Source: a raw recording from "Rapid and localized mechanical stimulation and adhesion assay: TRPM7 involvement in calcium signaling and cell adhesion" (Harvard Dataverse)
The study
The authors vibrate the soft gel beside single human umbilical vein endothelial cells (HUVECs) with a glass probe and follow intracellular calcium. One series varies the gel coating; the other compares siRNA against the ion channel TRPM7 with non-targeting siRNA.

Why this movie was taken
It is one of many single-field recordings, made because cells vary; this one belongs to the non-targeting siRNA control group (siRNA 2 days earlier), on a fibronectin-coated 20 kPa polyacrylamide gel at 37 °C. Left: DIC. Right: YPet/ECFP ratio of the Cameleon calcium sensor, log colour scale from blue (1.5 or less) through cyan (2.0), green (2.7) and yellow (3.7) to red (5 or more); higher means more calcium. Brightness follows sensor fluorescence; colour in dim areas is unreliable. Widefield, 40x, about 0.4 µm per pixel (inferred). There are 24 unevenly spaced frames over 701 s. Stimuli are logged between frames 5 and 6 (120-219 s) and between frames 13 and 14 (380-472 s). Imaging was paused for each, so the vibration is not filmed, and the probe position is not logged. Fluorescence was smoothed and background-subtracted, without bleach or drift correction.

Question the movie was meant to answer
Does calcium in this control cell change after each vibration and, if so, where, how much and for how long?

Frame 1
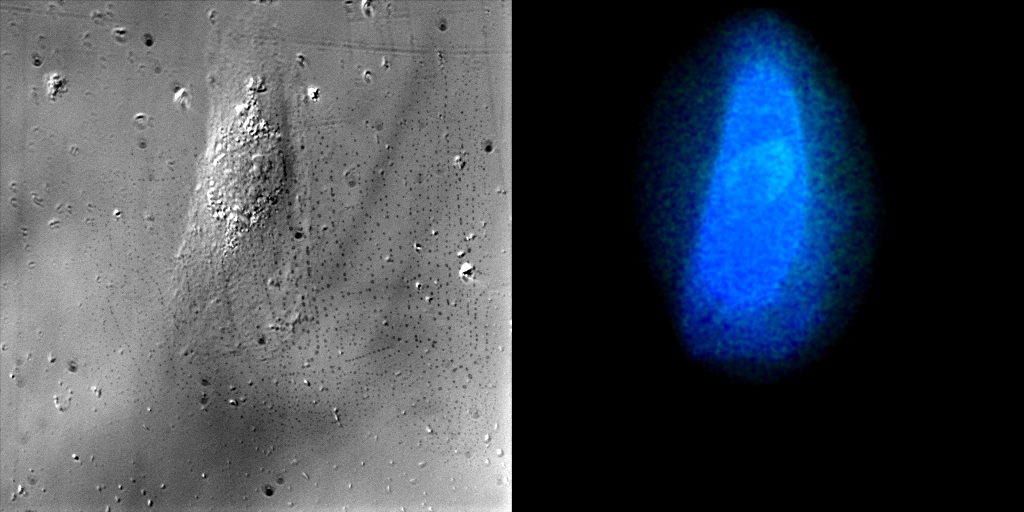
This is a single human endothelial cell, spread on a soft fibronectin-coated gel, which it grips through integrins linked to a contractile actin cytoskeleton. Resting endothelial cells generally hold cytosolic calcium near 100 nM by pumping it into the ER and out across the plasma membrane. Force can raise it by opening channels at the membrane or by driving IP3-dependent release from the ER; store depletion then recruits further entry. TRPM7 is one candidate channel, and since this cell received non-targeting siRNA, it should still have it. The vibrations, transmitted through the gel to the adhesions, will test whether the cell responds, and whether calcium starts locally or rises everywhere.

For now the cell appears to be at rest. It is polarised, with a narrow tapering end, a thick granular body packed with vesicles and organelles around the nucleus, and a broad, thin lamella at the opposite end. The Cameleon ratio is low and nearly even, roughly 1.6 to 1.8, with no local hot spot at the edges. An oval area in the cell body, probably the nucleus, reads slightly higher, about 1.8 against 1.73 in the cytoplasm around it. That may reflect how the sensor behaves there rather than more calcium. One frame cannot show whether this baseline is steady.

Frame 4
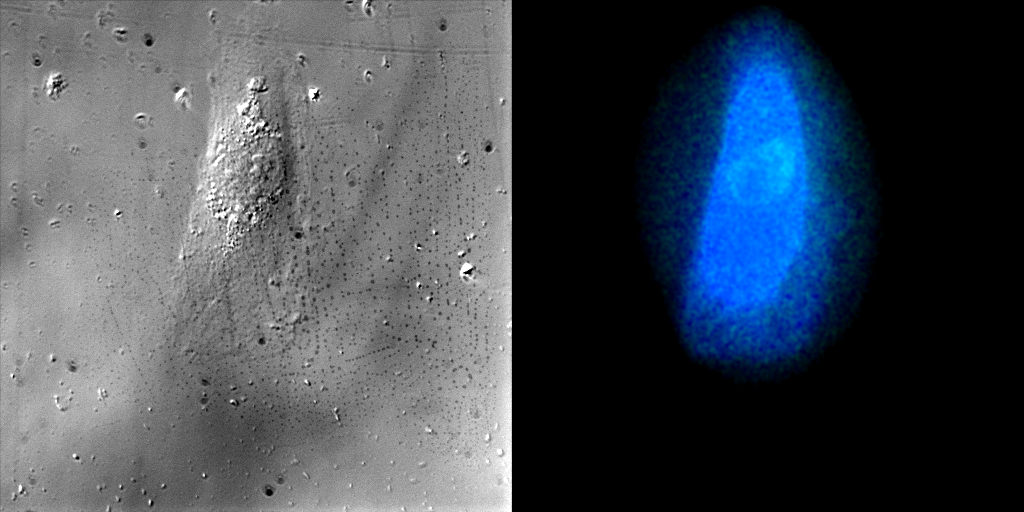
The cell holds its calcium at rest through the first 90 s. Calcium leaking in across the membrane and out of the ER is presumably matched by the plasma-membrane and ER pumps. The Cameleon ratio stays at about 1.6 to 1.9 from tapering end to lamella, with no wave, edge hot spot or spontaneous spike in any of the four samples. Endothelial cells can oscillate without stimulation, but a transient shorter than the 30 s sampling gap could have been missed here.

The lamella end of the body reads very slightly higher than at the start, by under 2%, while the tapering end reads lower by a similar amount. Opposite changes at the two ends suggest a small misalignment of the two sensor images along the cell rather than calcium moving, so a lamella change of this size should not count as a response.

The probable nucleus stays slightly above the cytoplasm throughout, so this is a standing difference rather than a passing signal. The cell's outline and granular body are unchanged, with no visible contraction or spreading.

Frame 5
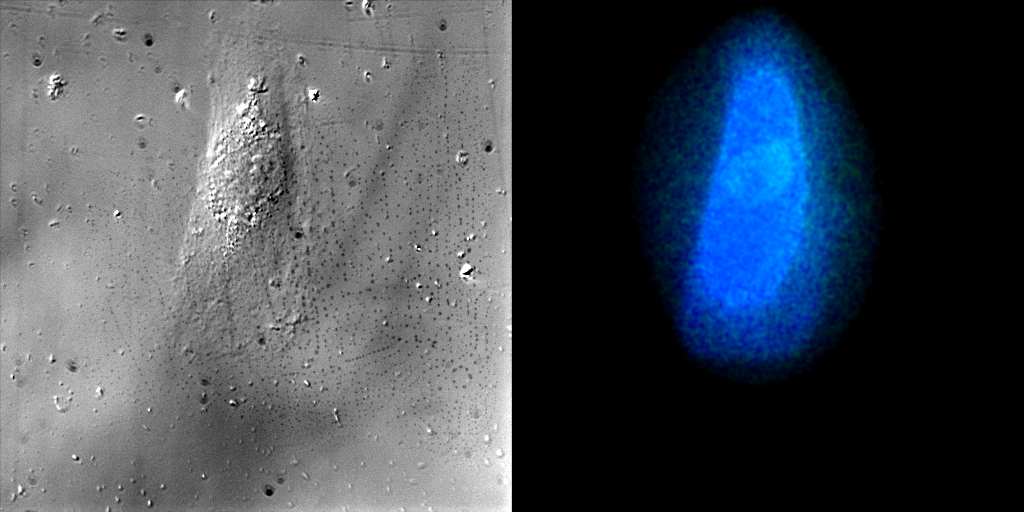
The cell is still at rest in this fifth sample, the last before the first vibration, so calcium entry and leak still appear to be balanced by pumping. The Cameleon ratio stays near 1.6 to 1.9 from the tapering end to the lamella, with no edge hot spot or wave. The probable nucleus remains slightly higher, about 1.8, and its faint internal pattern has shifted by no more than frame-to-frame noise. The granular body and cell outline also hold still, so there is no sign of contraction.

The five samples together give a steady resting baseline, and the slight rise at the lamella end has not grown. This makes a clear rise in the next frame easier to attribute to the vibration. However, imaging pauses until about 219 s, so a transient that starts and recovers during the gap would go unseen.

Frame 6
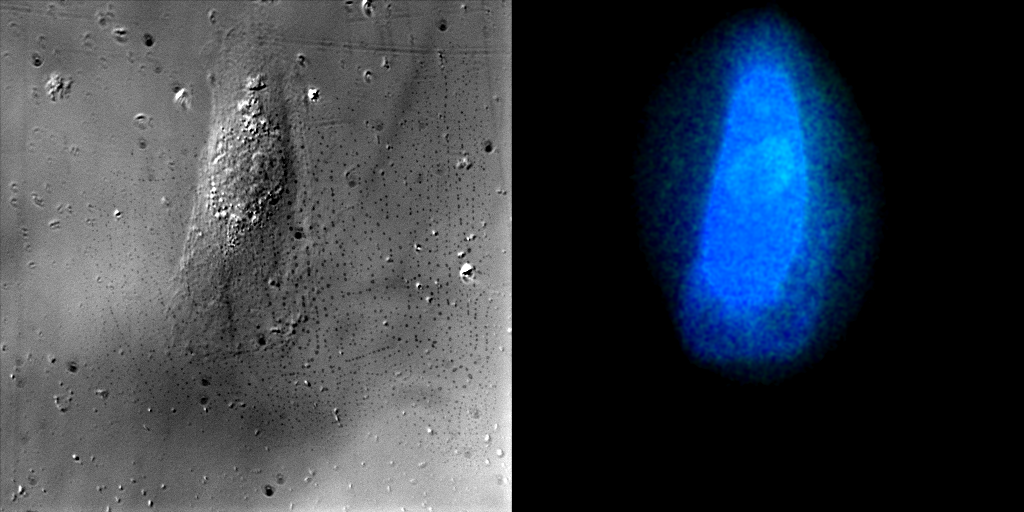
The first vibration has left no calcium rise that can be seen in this cell. This is the sixth frame, logged at 219 s, the first after the imaging pause. The Cameleon ratio is still about 1.6 to 1.9 from tapering end to lamella, with the probable nucleus about 1.8. There is no edge hot spot or whole-cell rise beyond the baseline variation.

The probe probably acted just beyond the lamella margin, where particles on the gel have been moved or lost during the pause. The lamella facing that spot still reads about 1.66, as before. Most likely, force reaching its adhesions did not open enough channels or trigger enough ER release to raise calcium. A transient cleared before this frame is possible but less likely, since the protocol resumes imaging as soon as the probe lifts. In other HUVECs, most such vibrations raise calcium, over the whole cell in 80% and locally in 20% of an earlier series (PMC3203865), so this cell, or this stimulus, is unusually quiet.

The cell keeps its outline, with no visible retraction. The granular body sits about 1 µm nearer the tapering end, and the lamella margin and flank ridges look sharper; refocusing could account for both, though slight displacement by the probe is also possible.

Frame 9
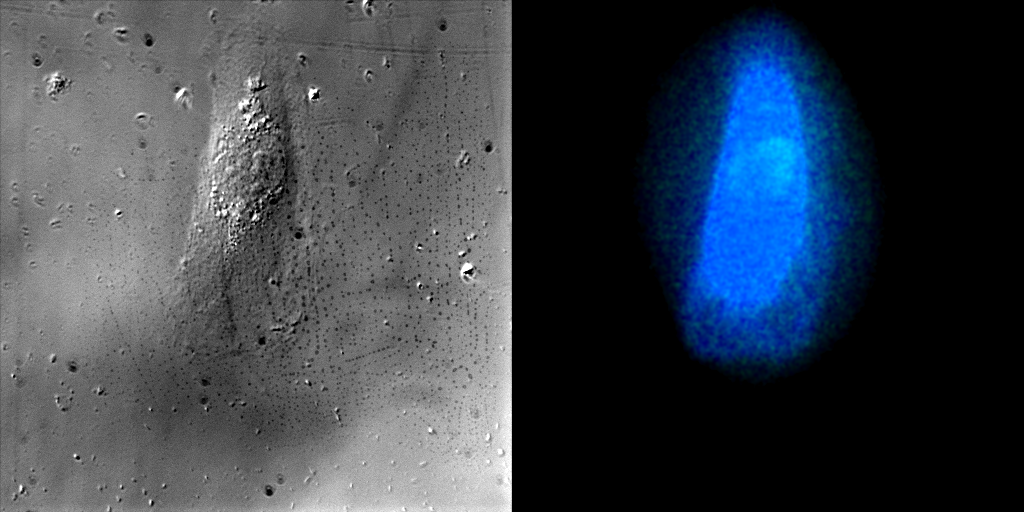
The cell stays at resting calcium over the three further samples, so no delayed or sustained response to the first vibration appears. The Cameleon ratio remains about 1.6 to 1.9 from tapering end to lamella. The body beyond the nucleus reads marginally higher in the latest sample while the tapering end reads lower. This is no larger than the baseline variation and fits a small offset between the sensor images.

By the log these samples fall at 224, 230 and 260 s, so they cover about the first 40 s after imaging resumed. That weakens the case for slow ER release or lasting store-operated entry, either of which should raise the whole cell. Even a transient of 10 s or so should have left a trace in the closely spaced first samples, unless it ended before they began. The lamella next to the disturbed gel shows no local rise either. TRPM7 level and the force reaching the adhesions were not measured, so the silence cannot be assigned to either.

The probable nucleus still reads about 1.8, with its higher side unchanged in place. Granules around it are slightly rearranged, perhaps by ordinary organelle traffic or a small focus change, while the cell shows no clear retraction or contraction.

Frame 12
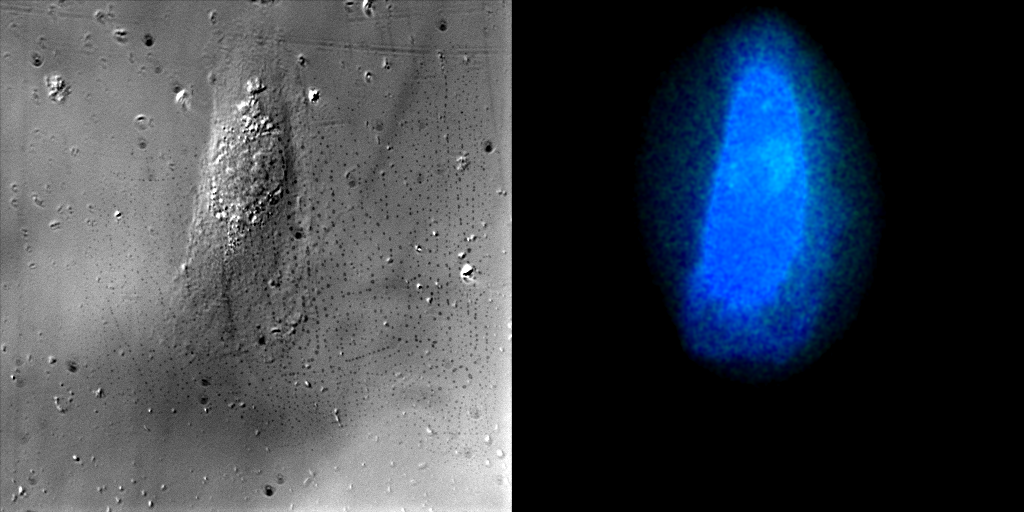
The cell remains at resting calcium, so the search for a late response to the first vibration stays negative. By the log these samples run to 350 s, a little over two minutes after imaging resumed. The Cameleon ratio holds near 1.6 to 1.9 from tapering end to lamella, with the probable nucleus still about 1.8. Slow ER release or lasting store-operated entry now looks still less likely, though a transient that ended before imaging resumed remains possible.

The flank beside the nucleus showed a thin, slightly higher rim in one sample, gone by the next. Channel opening at that edge could do this, but a slight offset between the two sensor images is likelier, since the opposite side dipped at the same time.

The body beyond the nucleus has lost the marginal rise noted at 244 s, which argues against a progressive creep there. The granules around the nucleus shift only slightly, and the cell keeps its outline, without visible contraction or retraction.

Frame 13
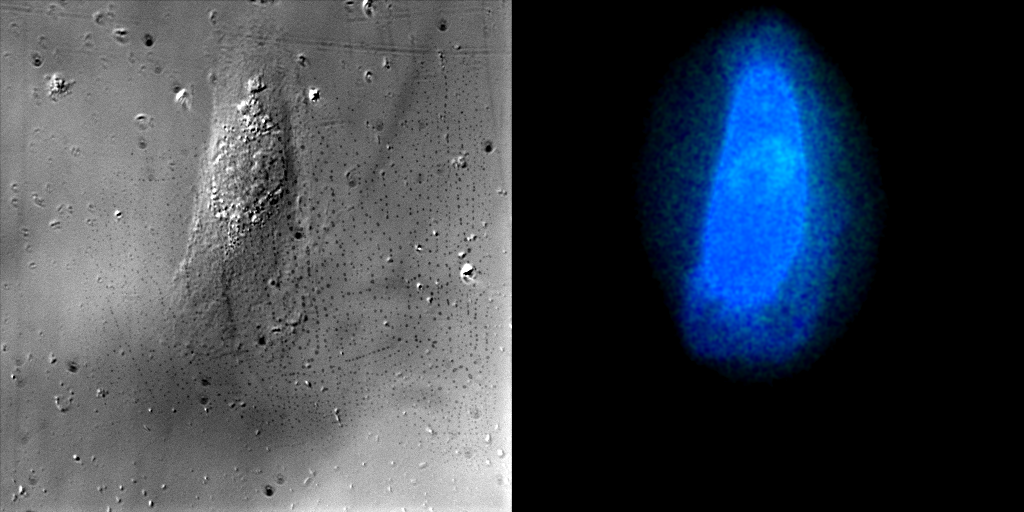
The cell reaches the second vibration still at resting calcium. This is the thirteenth sample, logged at 380 s, the last before the pause. The Cameleon ratio stays near 1.6 to 1.9 from tapering end to lamella, with the probable nucleus about 1.8 and no edge hot spot or wave.

The body and near lamella read very slightly higher than in the previous sample, resembling the marginal rise that came and went around 244 s. A change this small and diffuse is probably fluctuation in the ratio measurement; real calcium drift cannot be excluded, but it gives no clear sign of channel opening or ER release.

Nothing sampled in the roughly 160 s after imaging resumed shows a response to the first vibration; only a transient confined to the pause could have been missed. The granular body and outline hold, with no retraction, so the second vibration meets an apparently intact cell with a baseline close to the original.

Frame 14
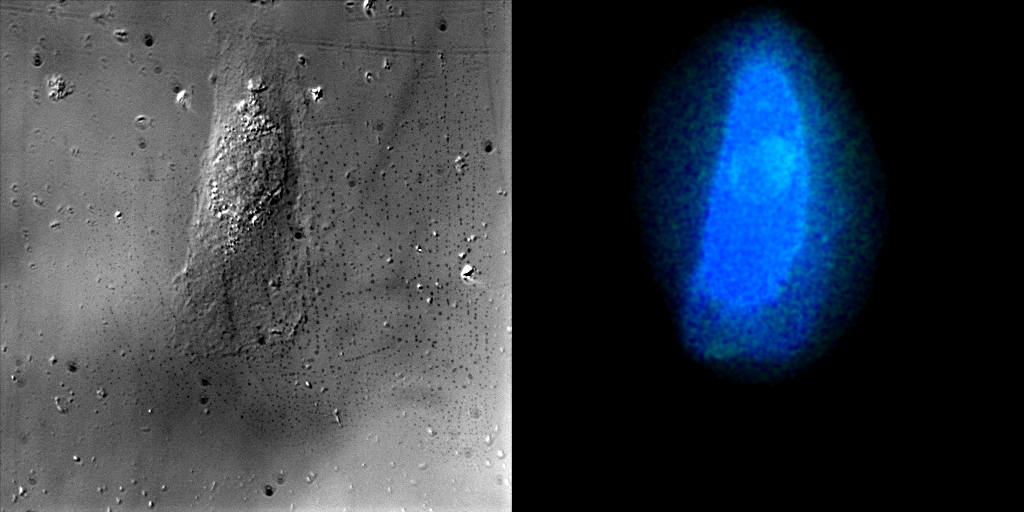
After the second vibration the cell shows a small, local calcium rise at the lamella's leading margin, without a whole-cell response. In this fourteenth frame, logged at 472 s and the first after the pause, a patch of margin roughly 15 µm across has a mean Cameleon ratio of about 1.77, against 1.65 before. That 7% rise is far outside the frame-to-frame variation seen there until now. The rest of the cytoplasm stays at about 1.6 to 1.9 and the probable nucleus at about 1.8, so no large ER release or whole-cell influx is under way.

The patch faces the gel just beyond the lamella, where several more particles have been lost during the pause, so the probe probably acted there again. Calcium entering through force-sensitive channels near the stretched adhesions is the likeliest cause. Local rises beside the probe are a known response type in HUVECs, in about a fifth of an earlier series (PMC3203865), but this frame does not identify the channel. Sensor signal is dim at the margin, yet equally dim regions along the flanks and at the tapering end did not rise.

The probable nucleus and one flank read slightly higher while the opposite flank dips, as a small offset between sensor images would produce. The lamella margin and its folds look sharper. Refocusing or ruffling could do this; similar sharpening after the first pause came without a ratio rise. The cell shows no clear retraction.

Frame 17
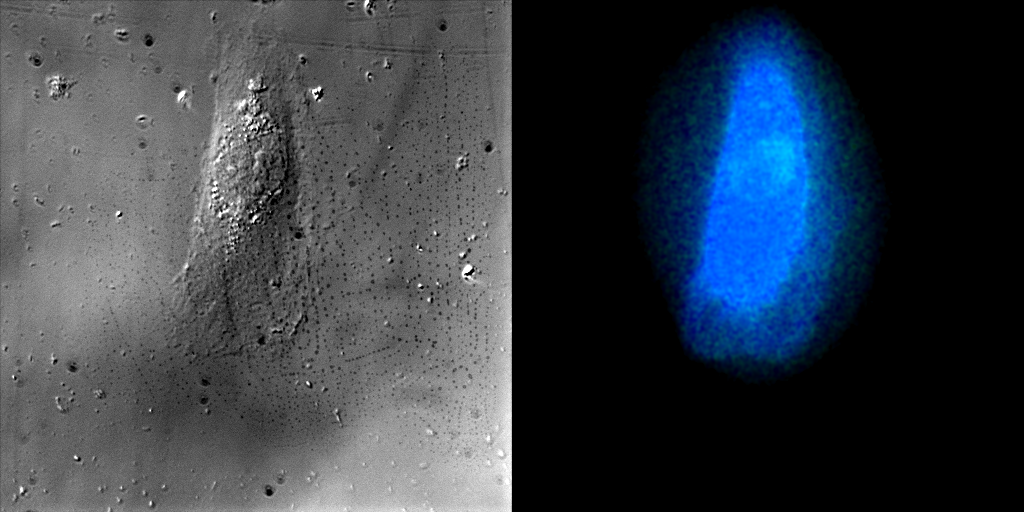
The local calcium rise at the lamella margin persists through these three samples and reaches farther into the lamella, while the rest of the cell stays at rest. By the log they fall at 478, 484 and 491 s, so all lie within 20 s of imaging resuming. The margin patch reads 1.77 in the first and about 1.74 in the next two, still 5% above its resting 1.65.

From the first of these samples a weaker rise, about 2 to 3%, extends along the margin and some 20 µm inward. It fades with distance and does not reach the nucleus, which stays at about 1.8, or the tapering end. This gradient fits entry near the stretched adhesions, with calcium diffusing inward and being buffered and pumped away before the ER amplifies it; local ER release is not excluded. The outer part of the spread is close to the size of the image-offset fluctuations, so its inner limit is uncertain, but the margin patch itself is well above them.

A whole-cell response of the kind driven by IP3-dependent release is absent so far, though late recruitment would need later samples to exclude. The flank difference beside the nucleus has eased, as expected of a temporary image offset. The cell shows no clear retraction.

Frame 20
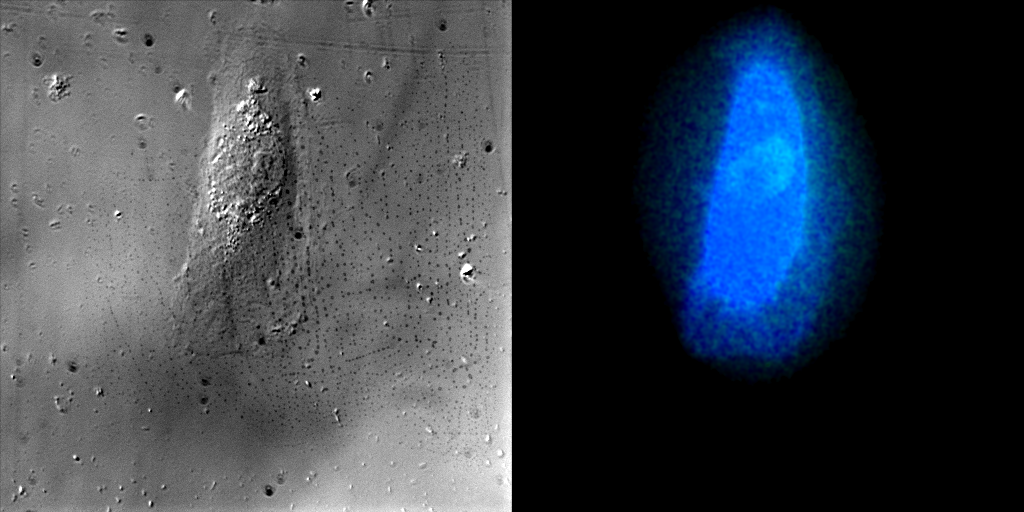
The cell has cleared the local calcium rise at its lamella margin. By the log these samples fall at 521, 551 and 581 s, and the margin is already back at about 1.64 in the first of them, 49 s after imaging resumed. The patch was still raised at 491 s, so it fell within the following 30 s. Pumping and diffusion into the larger cell body would return a small local load to baseline in this way once entry stopped.

The cytoplasm holds near 1.6 to 1.9, with no wave or whole-cell rise up to 581 s, nearly two minutes after imaging resumed. The local signal therefore appears not to have recruited delayed ER release or lasting store-operated entry. A slightly higher margin reading at 551 s is about 2% and gone in the next sample, too small to call a second event.

In the latest sample the probable nucleus and the neighbouring flank read slightly higher while the opposite flank dips, repeating the pattern expected of a small offset between sensor images. Granules beside the nucleus have rearranged modestly, probably through organelle traffic or a focus change, which could also explain the softer lamella folds. The cell shows no clear retraction.

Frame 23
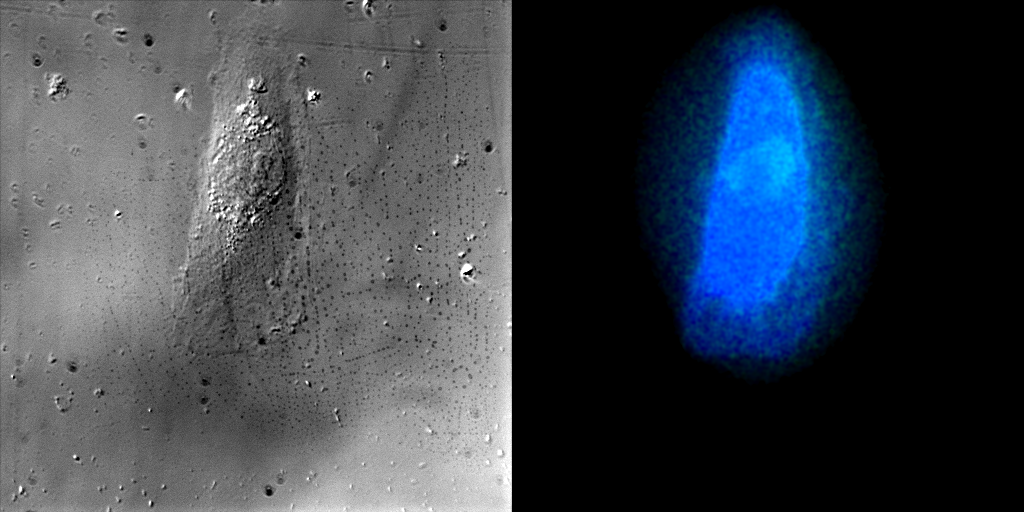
The cell still holds its calcium at rest. By the log, these three samples extend the view to 671 s, about three minutes and 20 seconds after imaging resumed following the second vibration. The Cameleon ratio remains near 1.6 to 1.9 through the cytoplasm, with no wave, spike or return of the rise at the lamella margin, so leak and entry again appear to be balanced by pumping. This follow-up is longer than the one after the first vibration and makes delayed ER release or store-operated entry following the local signal still less likely.

The probable nucleus stays at about 1.8. Its higher areas shift slightly between samples, but this is no larger than the usual flicker and does not spread into the cytoplasm.

Granules around the nucleus rearrange a little, probably through ordinary traffic or a focus change. The tapering end, flanks and lamella keep their positions, so the cell shows no visible contraction or loss of adhesion.

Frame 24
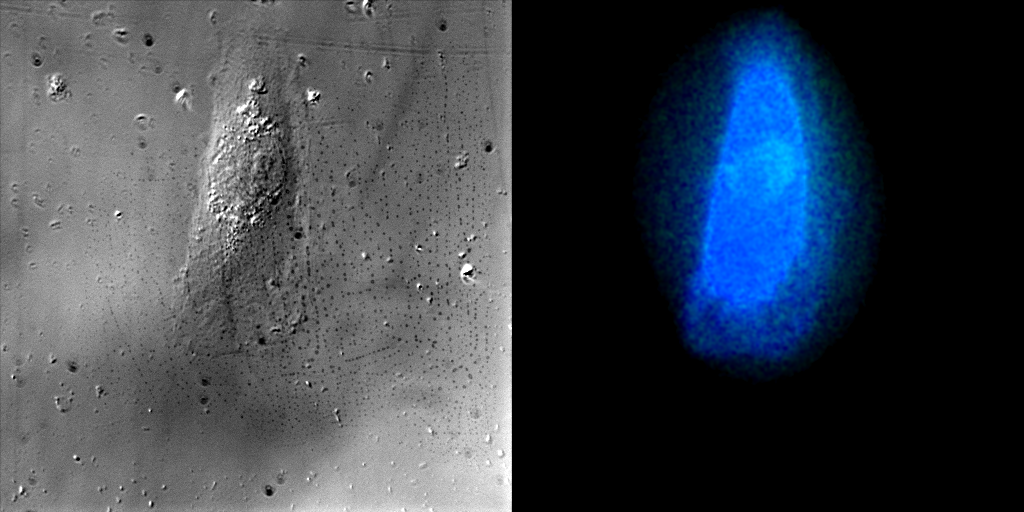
The cell ends the recording at resting calcium, nearly four minutes after imaging resumed following the second vibration. The Cameleon ratio is still about 1.6 to 1.9 through the cytoplasm, with the lamella margin at its resting 1.64 and no wave or spreading hot spot. The probable nucleus stays at about 1.8, and slight changes there and along one flank are within the usual flicker. The outline and granular body hold, without visible retraction.

For this control cell, the first vibration was followed by no detectable calcium change. The second was followed by a small local one: a rise of about 7% at the lamella margin next to the disturbed gel, present from the first sample at 472 s through 491 s and gone by 521 s. Calcium entry near the force, contained by buffering and pumping, is the likeliest cause, but no channel or calcium source was tested. The true peak may have come before imaging resumed.

TRPM7 level and the force reaching the adhesions were not measured, so neither the silence after the first vibration nor the weakness of the second response can be explained from this movie. The sensor did respond at the margin, but without calibration the rise cannot be turned into a calcium concentration.

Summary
An endothelial cell keeps cytosolic calcium low by pumping it out of the cell and into the ER. Force transmitted from the gel through integrin adhesions can raise it by opening membrane channels or triggering ER release. This cell was at rest from 0 s to the first pause (logged 120 s), with a Cameleon ratio of about 1.6 to 1.9 in the cytoplasm and about 1.8 in the probable nucleus. The ratio was the same when imaging resumed at 219 s and stayed so until 380 s. After the second pause the lamella margin read about 1.77 against a resting 1.65, and a weaker rise reached some 20 µm into the lamella. The margin was still raised at 491 s and back to rest by 521 s; the nucleus, body and tapering end did not follow. On both occasions particles on the gel just beyond that margin were moved or lost during the pause, which suggests the probe acted there. The cell kept its outline throughout, and its granules rearranged only modestly. Local entry near the force, contained by buffering and pumping, would explain this.

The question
The movie answers mostly. After the first vibration no calcium change beyond baseline fluctuation was visible, local or cell-wide, over about 160 s (frames 6–13 against 1–5). After the second, calcium rose locally at the lamella margin: the ratio was up about 7% at 472 and 478 s and 5% at 484 and 491 s (frames 14–17), then back to baseline by 521 s (frame 18). It lasted at least 19 s and ended within 49 s of imaging resuming. Equally dim parts of the cell did not rise, and similar sharpening of the lamella after the first pause brought no rise, so dim signal or refocusing is an unlikely cause. No whole-cell response followed in about 230 s. The true peak, and anything that ended within a pause, could be missed. The force delivered, TRPM7 level and calcium source were not shown, and one cell cannot represent the control group.

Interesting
First, the same cell was silent after one vibration and responded locally after the next, although the gel was disturbed beside the same margin each time. Most HUVECs in an earlier series responded over the whole cell (80%), the rest locally (PMC3203865). The second stimulus may have been closer or stronger, or the first may have sensitised the margin; I cannot tell which. Tracking beads in the gel during repeated, filmed vibrations would separate these.

Second, the local rise stayed local. Whole-cell responses in HUVECs need ER release through phospholipase C and IP3 (PMC3203865), so entry here may have been too small to trigger it. That is a guess; removing external calcium, or imaging ER calcium at the same time, would test it.

Third, the probable nucleus read higher than the cytoplasm in every sample, 1.80 against 1.73, and did not change with the margin signal. More calcium there is less likely than sensor behaviour, since nuclear and cytosolic calcium usually equilibrate and the nuclear environment can alter how indicators read (PMC8467696). A nuclear dye and ionomycin/EGTA calibration would settle it.

